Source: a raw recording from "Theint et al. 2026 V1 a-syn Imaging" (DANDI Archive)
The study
Lewy body dementias involve alpha-synuclein aggregates in cortical neurons and impaired visual perception. The authors inject primary visual cortex (V1) of Thy1-jRGECO1a mice with alpha-synuclein pre-formed fibrils, which seed aggregates, or a control solution, and image the awake mice through a cranial window over the following months.

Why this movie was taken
It is one of many recordings collected to compare spontaneous and visually evoked activity; it was not chosen for what it shows. Mouse 600, awake and head-fixed, 6 months after injection; which injection it received is not stated. Upper layers of V1. Left: jRGECO1a fluorescence, a calcium indicator that brightens in neurons and their processes when they fire; aggregates are not reported. Right: same field, dF/F against each pixel's 30th percentile in the clip, 0% black to +69% white; faint flickering grain is photon noise. By protocol, gratings in one of 8 directions drifted for 1 s with 3 s of gray between, shown to the opposite eye; onsets and directions are not in the file. Excerpt of 59.6 s, 150 frames, each averaging 4 raw frames taken at 10 Hz (0.4 s per frame); 1.1 µm pixels. Frames are rigidly aligned and smoothed; motion in depth remains and bleaching is uncorrected.

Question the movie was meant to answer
Which neurons or processes in this field change in fluorescence during grating presentation, when, and how strongly?

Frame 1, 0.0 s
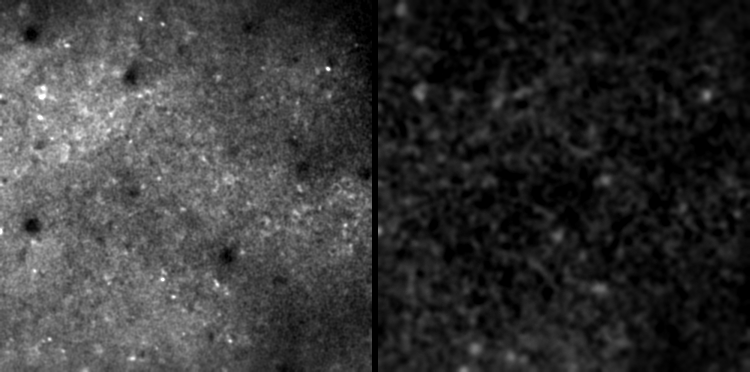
This is a patch of upper-layer visual cortex in an awake mouse, where a dense mesh of axons and dendrites surrounds a few cell bodies. Thy1 drives jRGECO1a mainly in pyramidal cells. When these cells fire, calcium enters through voltage-gated channels and the indicator brightens within tens of milliseconds. In other mice of this kind it then loses half its signal within 0.1 to 0.2 s (PMC6181368), so a brief burst should span one to two frames here. Most of the resting fluorescence comes from this neuropil. A few rounded, soma-sized profiles stand out from it, some as rings because the indicator carries a nuclear export signal, while the dark round gaps are probably penetrating vessels. The small, intensely bright puncta are probably jRGECO1a that has accumulated in lysosomes, where it no longer responds to calcium (PMC4846379), or autofluorescent lipofuscin; they cannot be read as alpha-synuclein.

Many V1 neurons prefer particular grating directions, so each drift should recruit a different subset, on top of spontaneous firing and arousal. The experiment asks whether seeded aggregates alter that balance.

At this moment the network is quiet: dF/F is near baseline almost everywhere, and a few compact spots are modestly raised. One frame cannot show whether these are rising or decaying, or whether a grating is on.

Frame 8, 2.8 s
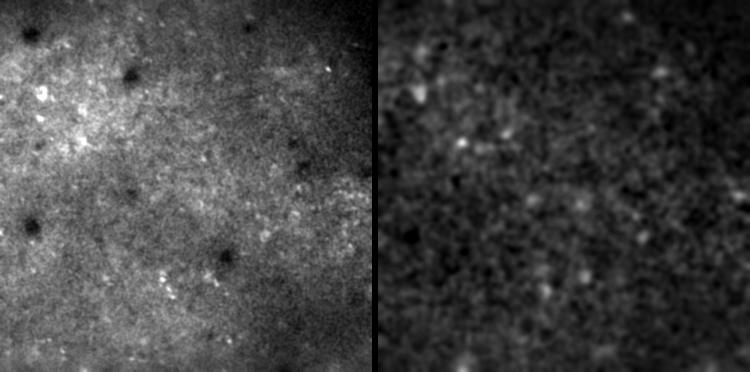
Small groups of neurons fire in turn against a quiet network. By 0.4 s a few compact, roughly soma-sized profiles, widely separated, have brightened together; one more joins near the edge by 0.8 s, and most have faded by 1.6 s. That fits brief bursts followed by calcium clearance. A different, weaker set is active at 1.6 to 2.0 s, including an elongated profile that could be a soma with its proximal dendrite. By 2.4 s nearly everything has settled. Such scattered, non-overlapping groups could be cells tuned to a grating or spontaneous coactivity; without onsets these cannot be separated.

At 2.8 s the neuropil rises broadly, with new spots among it. Shared input or arousal could do this, but some steady puncta dim as others brighten, so the brain has probably shifted in depth, perhaps as the mouse moved. These new spots are therefore weaker evidence of firing than the earlier ones.

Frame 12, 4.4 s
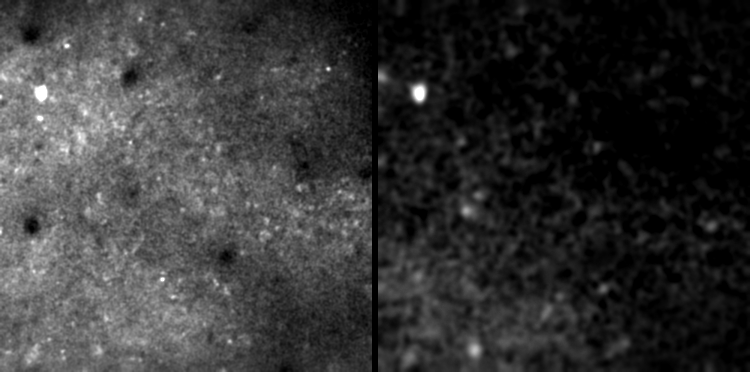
Two neurons fire strongly one after the other while most of the network stays quiet. A soma-sized profile near the speckled neuropil brightens by 3.2 s, peaks at 3.6 s, is fading at 4.0 s and is gone by 4.4 s. Lasting more than one frame, this suggests a train of spikes, with calcium then cleared. As it declines, a second probable soma, only modestly raised since 2.8 s, climbs at 4.0 s and is brightest at 4.4 s; its darker centre, perhaps the nucleus, fills in. So that 2.8 s spot probably did mark a cell becoming active. The staggered peaks could reflect different tuning or independent spontaneous firing, and do not imply that one drives the other.

The neuropil dims on one side while staying raised on the opposite side. Regional input could differ, but a row of steady puncta also fades, so tilt or depth drift is likelier. Both cells change far more than their surroundings, so firing explains them better, though drift may distort their amplitudes.

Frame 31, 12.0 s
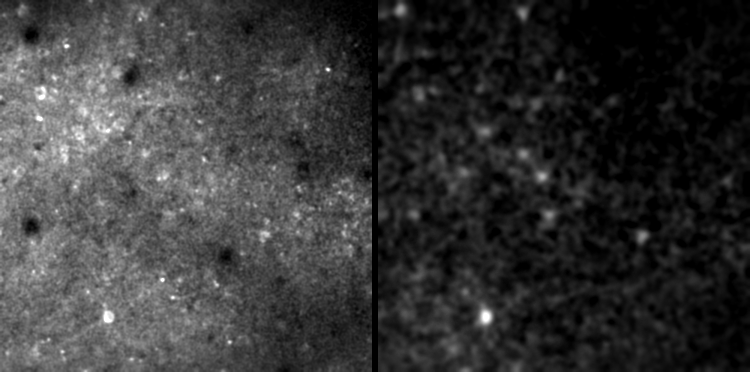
The network alternates between broad coactivity and quiet, with some neurons taking part repeatedly. The soma that fired at 4.4 s stays bright to 5.6 s and falls back to a ring with a dark centre, supporting its identity as a soma. It then fires again, at 8.4 to 8.8 s and from 10.4 to 11.2 s. A central soma bursts alone at 4.8 s.

From 6.0 to 7.2 s a larger group joins in. A soma beside a vessel and a ring-shaped neighbour below it switch on at about 6.0 s, with an oblique process nearby that is probably a dendrite. The cell near the speckled neuropil follows at 6.4 to 7.2 s, with a lower-field soma and several weaker profiles. Most have dimmed by 8.0 s, and few profiles remain raised at 9.6 s. The cell near the speckled neuropil is active again at 10.4 to 10.8 s. By 12.0 s a different soma, in the lower field, dominates.

Neuropil is highest near 2.8 to 3.6, 7.2 and 10.0 to 10.4 s, close to the 4 s grating cycle, so part of the 2.8 s rise may be visual drive. Three rises are too few to confirm this; arousal or motion could also contribute. Changing directions could explain why membership only partly overlaps.

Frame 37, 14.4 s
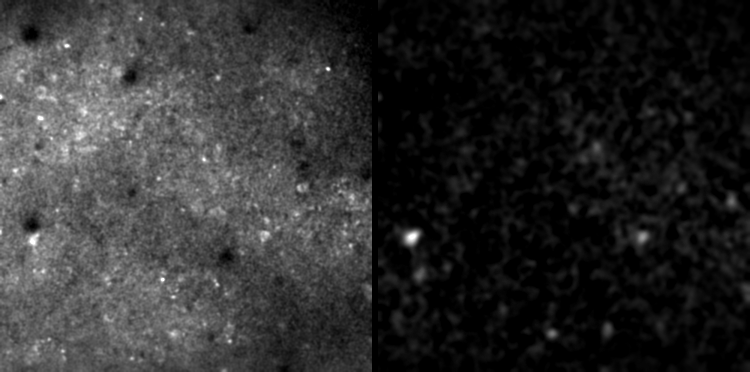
A group of neurons that fired together at 6.4 to 6.8 s fires together again, after two other cells have burst alone, and with no broad rise in the neuropil. The soma that dominated at 12.0 s is nearly back to baseline by 12.8 s. A centrally placed soma, faint at 12.4 s, is bright from 12.8 to 13.6 s and fades by 14.4 s. At 13.2 to 13.6 s the soma beside the vessel, the ring-shaped neighbour below it and the same lower-field soma switch on almost together. The vessel-side soma holds its peak through 14.0 s with faint extensions, probably calcium in its proximal dendrites, and is still bright at 14.4 s, while its two partners decline. Its longer signal suggests sustained firing rather than slower clearance.

Recruitment of the same cells twice suggests shared input or mutual connections, perhaps because a similar stimulus returned, though a spontaneously recurring group would look the same. The central soma starts earlier, so the whole sequence is not one volley. The cell near the speckled neuropil reappears at 14.4 s.

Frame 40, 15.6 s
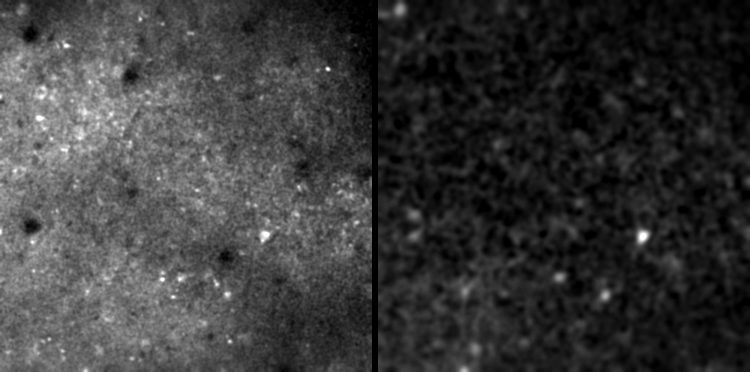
Activity passes from the vessel-side soma to the cell near the speckled neuropil, with a brief central burst between. The vessel-side soma dims over 14.8 and 15.2 s, fitting calcium clearance once firing slows and stops. As it dims, a central soma brightens at 14.8 s only, suggesting a short burst. The cell near the speckled neuropil is back near baseline at 14.8 s, weakly raised at 15.2 s and strongest at 15.6 s, so it probably fires again rather than sustaining one response.

At 15.2 to 15.6 s the neuropil also rises, most clearly below the vessel-side soma, where faint lines radiate from a small bright spot, perhaps branching dendrites. The rise peaks 12.0 s, or three grating cycles, after the neuropil peak at 3.6 s, so it is compatible with visual drive. The steady puncta keep their brightness within a few percent while the neuropil gains about 5%, so a large depth shift is not needed to explain it. The strongest cell far exceeds its surroundings, making firing its likelier explanation.

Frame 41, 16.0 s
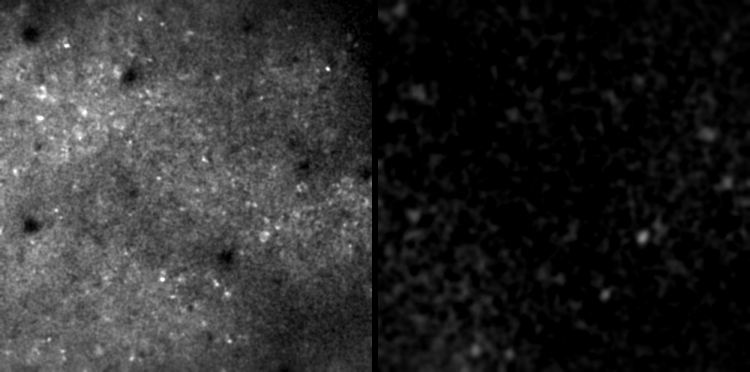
The brief rise in activity ends, and the cell near the speckled neuropil starts to clear its calcium. That cell falls from its 15.6 s peak to roughly half within one frame but stays well above its surroundings, as expected if firing has stopped or slowed and the indicator is still decaying.

The surrounding neuropil falls to near baseline through the centre, staying slightly raised below the vessel-side soma, where the faint radiating lines are no longer distinct. The ring-shaped somata and steady puncta look much the same before and after, so the end of a shared input to these axons and dendrites explains the fall at least as well as movement does. The frames do not say whether that input was a grating, arousal or spontaneous activity.

Of two smaller spots below the strong cell, one disappears within the frame. The other dims but persists, leaving brief activity possible in both.

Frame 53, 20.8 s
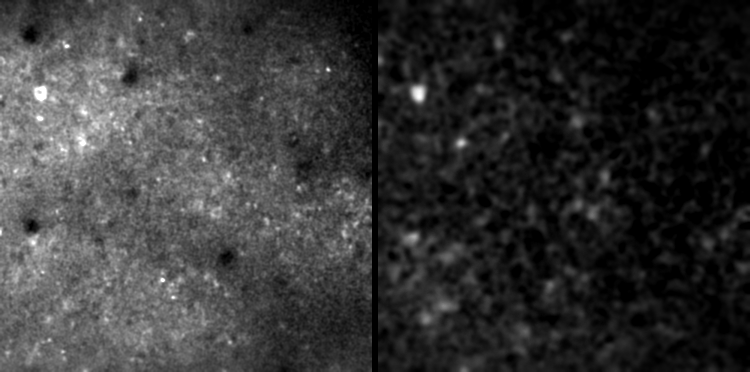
The network falls silent, then separate neurons fire in an overlapping sequence. The low point is 16.4 s, when the neuropil dims by about 10% across the whole field within one frame while steady puncta keep their brightness. That pattern fits a drop in neuropil calcium better than lost focus or absorbed light, although small movements remain possible. By 17.2 s the ring-shaped soma in the brightest neuropil, the cell that fired at 4.4 s, is active again with a central soma and the cell near the speckled neuropil. By 18.4 s the ring-shaped cell has faded, while the vessel-side soma active at 14.0 s is the brightest, again with its weaker neighbour below. It declines over the following frames, consistent with calcium clearance. A soma at the edge of the brightest neuropil adds a strong burst at 18.8 s.

At 19.2 s neuropil and several small spots are raised, then the field dips at 20.4 s, 4.0 s after the previous low. This mildly favours visual drive.

The ring-shaped soma rises modestly at 20.0 s and strongly at 20.8 s, its dark centre largely filling in, so it probably fires a fresh spike train. Some steady puncta fade as it brightens, so depth drift may distort its amplitude.

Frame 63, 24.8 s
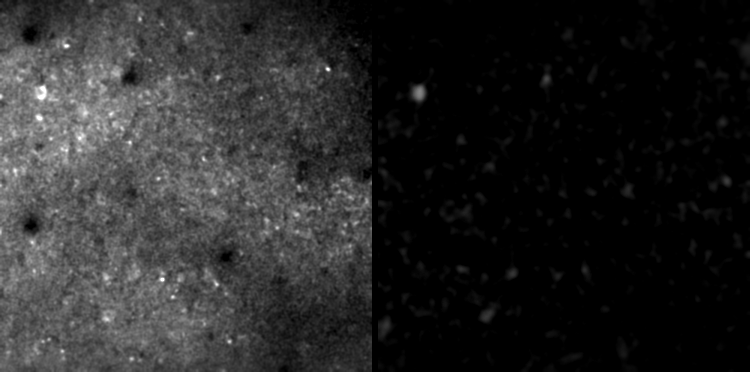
The ring-shaped soma ends a prolonged bout of firing and then, after a pause, fires again. Its calcium stays high through 22.4 s, is much lower by 22.8 s and reaches baseline by 23.6 s. Clearance takes well under a second in these cells, so the 20.8 to 22.4 s signal implies continued spiking. By 24.8 s the soma is moderately raised again, its dark centre visible, while a steady punctum beside it changes little throughout. This makes depth drift an unlikely cause of this cell's large swings, easing my earlier worry about its amplitude.

Other cells fire around it. An upper-central soma bursts strongly at 21.2 s and is back down by 22.0 s. An elongated profile beside the speckled neuropil, also active at 3.2 to 3.6 s and 11.2 s, brightens at 23.2 s. The lower-field soma that dominated at 12.0 s is raised by 23.2 s, peaks sharply at 24.0 s alongside a smaller nearby profile, then nearly clears by 24.8 s. Its two strong bursts lie 12.0 s apart, a whole number of 4 s cycles, which allows visual drive without proving it. By 24.8 s the wider network is almost silent.

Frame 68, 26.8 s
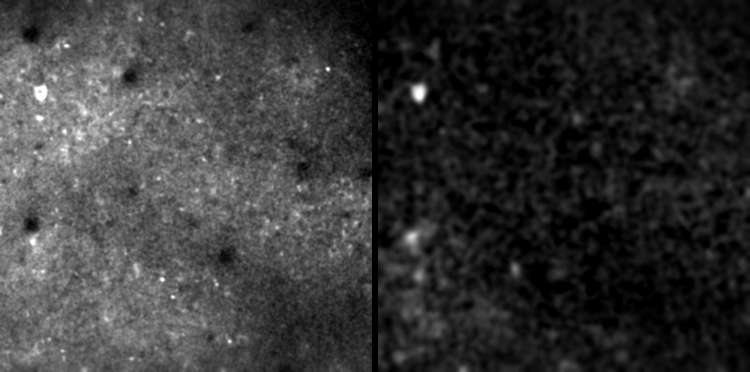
The ring-shaped neuron's bout at 24.8 s proves brief. Its calcium reaches baseline by 26.0 s, then climbs steeply at 26.4 and 26.8 s until its dark centre fills in, so it probably fires a fresh, stronger spike train. As its earlier signal fades, neighbouring somata brighten, one at 25.2 s and others by 25.6 s, then clear together by 26.0 s. That suggests a short burst in a local group, perhaps through shared input. A cell in the distant speckled neuropil peaks at 25.6 s too, but declines more slowly. An oblique process also appears briefly beside a weakly active profile, probably a dendrite.

At 26.8 s the vessel-side soma that fired at 6.4, 14.0 and 18.4 s brightens again, with the neuropil below it. This timing is compatible with the suggested 4 s rhythm, favouring visual drive. Some puncta vanish and distant ring-shaped somata blur, so a depth shift may contribute. The ring-shaped neuron was already rising at 26.4 s, making firing the better explanation there.

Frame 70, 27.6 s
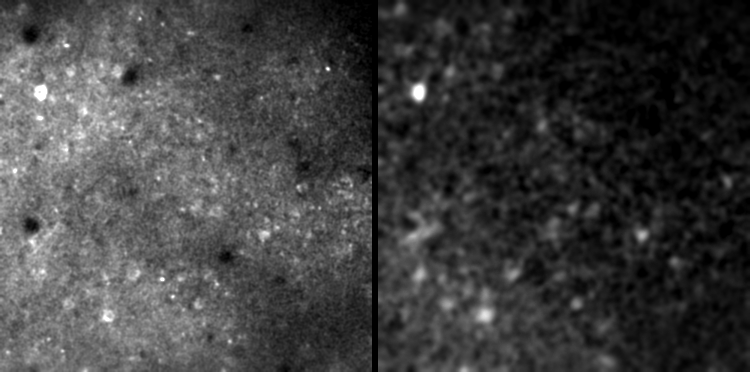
Several neurons join the activity that began at 26.8 s, while the ring-shaped neuron keeps firing in bouts. Its calcium dips at 27.2 s, exposing the dark centre, then refills it by 27.6 s; the steady punctum beside it barely changes, so a pause and a fresh burst are likely. The cell near the speckled neuropil switches on abruptly at 27.2 s and is clearing by 27.6 s, as after a short burst. Among a scattered group beyond the lower vessels, two somata peak at 27.2 s. A third, the lower-field soma that fired at 12.0 and 24.0 s, keeps rising to 27.6 s, probably from continued firing.

Neuropil also rises, to one of its highest levels, at 27.6 s. This coactivity falls near the suggested 4 s rhythm, favouring visual drive. Steady puncta keep their brightness, which argues against a large depth shift, although faint ring-shaped somata emerge. The vessel-side soma stays raised, and oblique, branching processes appear beside it. Similar ones showed when it fired at 6.0 s, so they are probably its dendrites filling with calcium, though a small focus change could also reveal them.

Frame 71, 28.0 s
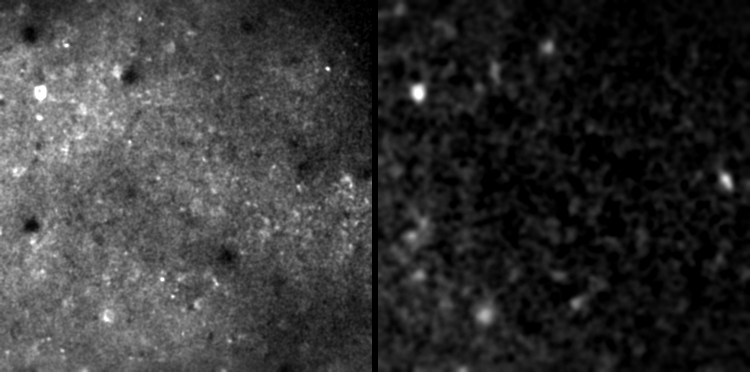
The activity that began at 26.8 s breaks up: most of the neurons fall quiet, while a few keep firing or start. The ring-shaped neuron stays near its peak with its dark centre still filled, so it is probably still spiking, since its calcium would otherwise have begun to clear. The cell near the speckled neuropil returns to baseline, completing a short burst. The lower-field soma that was still rising at 27.6 s now dims but remains raised, consistent with slowed firing. Beside the speckled neuropil, the elongated profile that was only faint jumps in brightness, as it did at 23.2 s. A small, weaker soma-like spot appears far from it.

The surrounding neuropil darkens broadly, and the branching process beside the vessel gives way to compact spots as the vessel-side soma fades. Thin dendrites should lose their calcium signal quickly once the cell slows, so this fits the end of a shared response. A small movement through focus could add to it, but the steady puncta give no sign of a large one.

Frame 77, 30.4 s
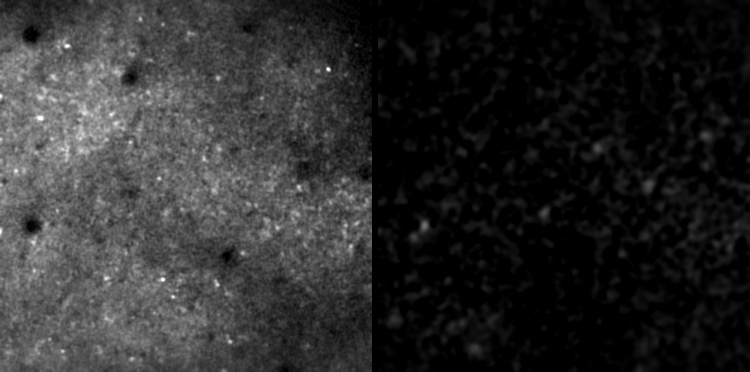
The ring-shaped neuron ends its bout while other cells fire briefly, and the network then falls nearly silent. Its soma is slightly dimmer at 28.4 s, shows its dark centre again by 28.8 s and is close to baseline by 29.2 s. The steady punctum beside it persists, so the fall is calcium clearance after spiking stops. The lower-field soma also clears by 28.8 s.

Beside the speckled neuropil, the elongated profile bright at 28.0 s nearly vanishes by 28.4 s. Two different spots appear at 28.8 s, followed by an adjacent pair at 29.2 s, one of which lasts to 29.6 s. These could be short bursts in separate cells, but several ring-shaped somata emerge there together, so a focus shift may contribute.

Neuropil rises again from 28.8 to 29.6 s, almost as far as at 27.6 s but strongest on the speckled side rather than in the lower field. Coming 2 s after the 27.6 s peak, it is out of step with the suggested 4 s rhythm, favouring a second input, arousal or motion. By 30.4 s the rings are indistinct, so refocusing may deepen the apparent silence.

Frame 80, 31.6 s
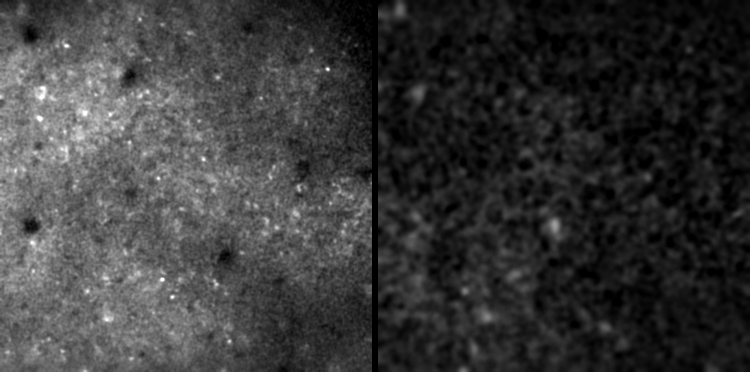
The network leaves its near-silence with weak, brief activity in a few cells, and no neuron sustains a strong bout. A compact central profile, faint at 30.4 s, brightens sharply at 30.8 s with a curved profile beneath it, and has largely faded by 31.2 s, consistent with a short burst and calcium clearance. The lower-field soma that fired at 12.0, 24.0 and 27.6 s is raised again at 31.2 to 31.6 s, weakly this time. Another one below the centre switches on at 31.6 s, perhaps starting a separate burst.

Neuropil rises broadly from 30.8 s and peaks at 31.6 s, 4.0 s after the 27.6 s peak, which supports visual drive. Ring-shaped somata sharpen at 31.2 to 31.6 s, so focus may change slightly, but the steady puncta hold their brightness while the neuropil gains about 5%. The ring-shaped soma in the brightest neuropil stands out in raw fluorescence with only a modest rise in dF/F, so it could be weakly active or simply in better focus.

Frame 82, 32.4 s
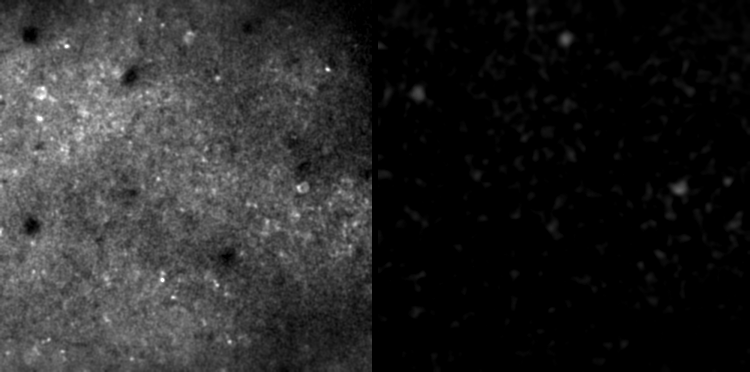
The weak activity that began at 30.8 s ends, and a few somata stand out as the surrounding neuropil falls to baseline or below. The soma below the centre, which switched on at 31.6 s, stays raised at 32.0 s, extending downward perhaps into a proximal dendrite, and has nearly cleared by 32.4 s, as after a short spike train. The lower-field soma is already gone by 32.0 s. Neuropil falls first on the speckled side, then almost everywhere. The low at 32.4 s comes 0.8 s after the 31.6 s peak, the same spacing as between 15.6 and 16.4 s. Steady puncta keep their brightness as it falls, so fading input is a reasonable reading, though the uneven drop could include some tissue tilt.

By 32.4 s, one soma beside a vessel near the speckled neuropil and another far from it appear abruptly as rings. Both could be starting to fire, although sharper focus could also reveal them. The ring-shaped soma in the brightest neuropil gains dF/F at 32.0 s and remains raised as its surroundings dim, so it is probably weakly active.

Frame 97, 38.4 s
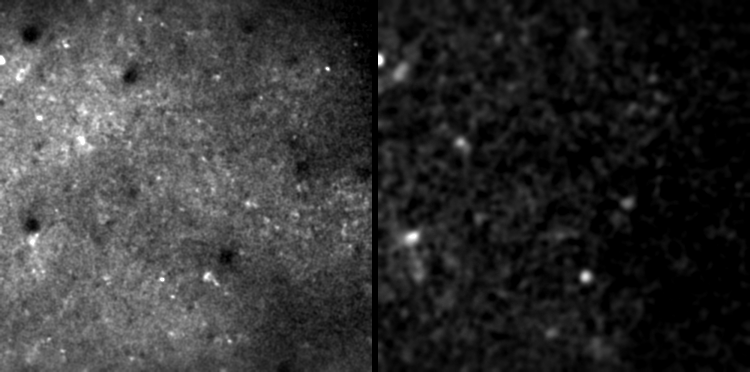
The ring-shaped neuron in the brightest neuropil fires two separate bursts, and scattered coactivity follows. It flares at 32.8 s, together with a few weaker profiles below it and in the lower field, and has nearly cleared by 33.6 s. Little fires until a compact central profile brightens at 35.2 s as neuropil recovers in the lower field. From 36.0 to 36.8 s the ring-shaped neuron fires strongly again, its dark centre filling far beyond its in-focus brightness at 32.4 s, so focus alone cannot explain it. One of the same weaker partners is raised at 36.8 s, 4.0 s after 32.8 s. The neuron is gone by 37.6 s, through calcium clearance and perhaps defocus, because a different ring-shaped soma nearby is visible instead.

At 38.4 s several separated cells are bright together: one at the field edge, that neighbouring ring, one lower in the bright neuropil, one beside the lower vessel, and the vessel-side soma that has fired repeatedly, with a faint trailing process, perhaps a dendrite. Neuropil rises broadly. The 32.8 and 36.8 s events fit the 4 s rhythm, allowing visual drive, though the 38.4 s group falls off that timing and depth change may inflate it.

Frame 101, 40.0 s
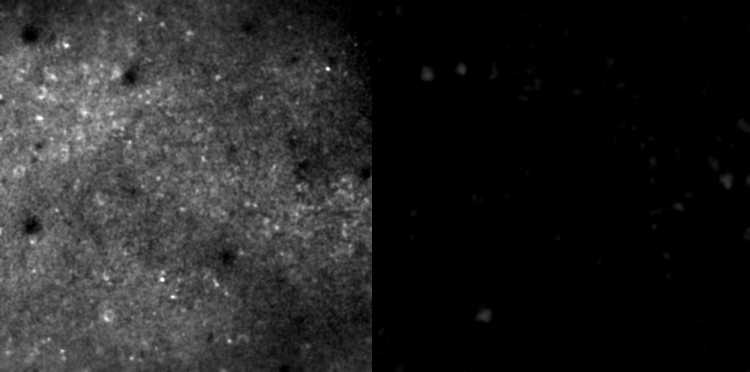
The scattered coactivity breaks up cell by cell, and a separate burst follows in the lower field. The cell beside the lower vessel clears most of its calcium by 38.8 s, and the edge cell fades by 39.2 s. The vessel-side soma stays bright at 38.8 s and then declines through 39.6 s, suggesting a longer spike train; its faint trailing process is lost sooner, perhaps because thin dendrites clear calcium faster. A compact profile in the bright neuropil is active mainly at 38.8 s. The lower-field soma seen at 12.0, 24.0, 27.6 and 31.6 s begins to brighten at 39.2 s and peaks at 39.6 s. Its bursts keep falling on nearly the same point of a 4 s cycle, which favours visual drive of this cell.

Between 39.2 and 39.6 s one ring-shaped soma in the brightest neuropil gives way to another, so the plane probably shifts slightly. At 40.0 s nearly the whole field falls below baseline in one frame, while steady puncta are unchanged. Because the baseline is each pixel's 30th percentile rather than true silence, neuropil that is usually somewhat active can fall below it when input pauses. A pause in input and a small depth change both remain possible.

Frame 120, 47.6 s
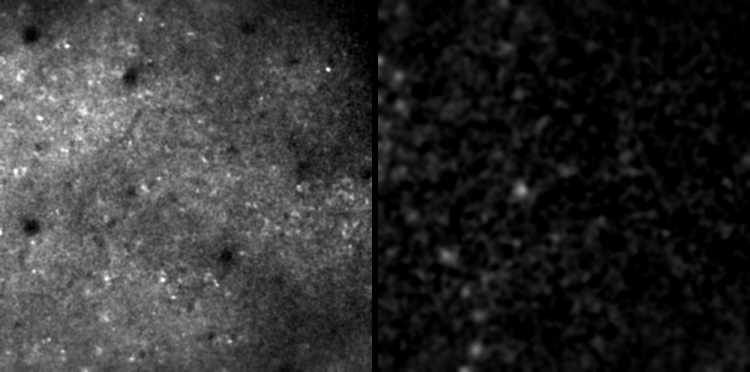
The near-silence at 40.0 s persists at 41.2 s, then activity returns in steps and culminates in brief strong responses in a few neurons. The lower-field soma is gone by 41.2 s, so its bout has ended. Neuropil recovers by 43.6 s, when the elongated profile beside the speckled neuropil is active and the lower-field soma only faintly so, then dips at 44.4 s. The earlier peak at 15.6 s and low at 16.4 s had the same spacing. By 46.4 s the neighbouring ring-shaped soma in the brightest neuropil is intense even in raw fluorescence, and another near the upper vessel, faint at 41.2 s, is strongly active; a weaker cell in the speckled neuropil joins them. At 46.8 s an upper-central soma fires just as strongly for a single frame. By 47.6 s most are near baseline, consistent with short spike trains and calcium clearance, while a central soma has become active with weak spots in the lower field. These cells far exceed their surroundings, making firing likelier than focus.

Neuropil is stronger in the lower field at 44.0 s but higher up by 45.2 s, as changing tilt or regional input could produce. The 46.4 to 46.8 s responses roughly fit the 4 s rhythm, but spontaneous coactivity remains possible.

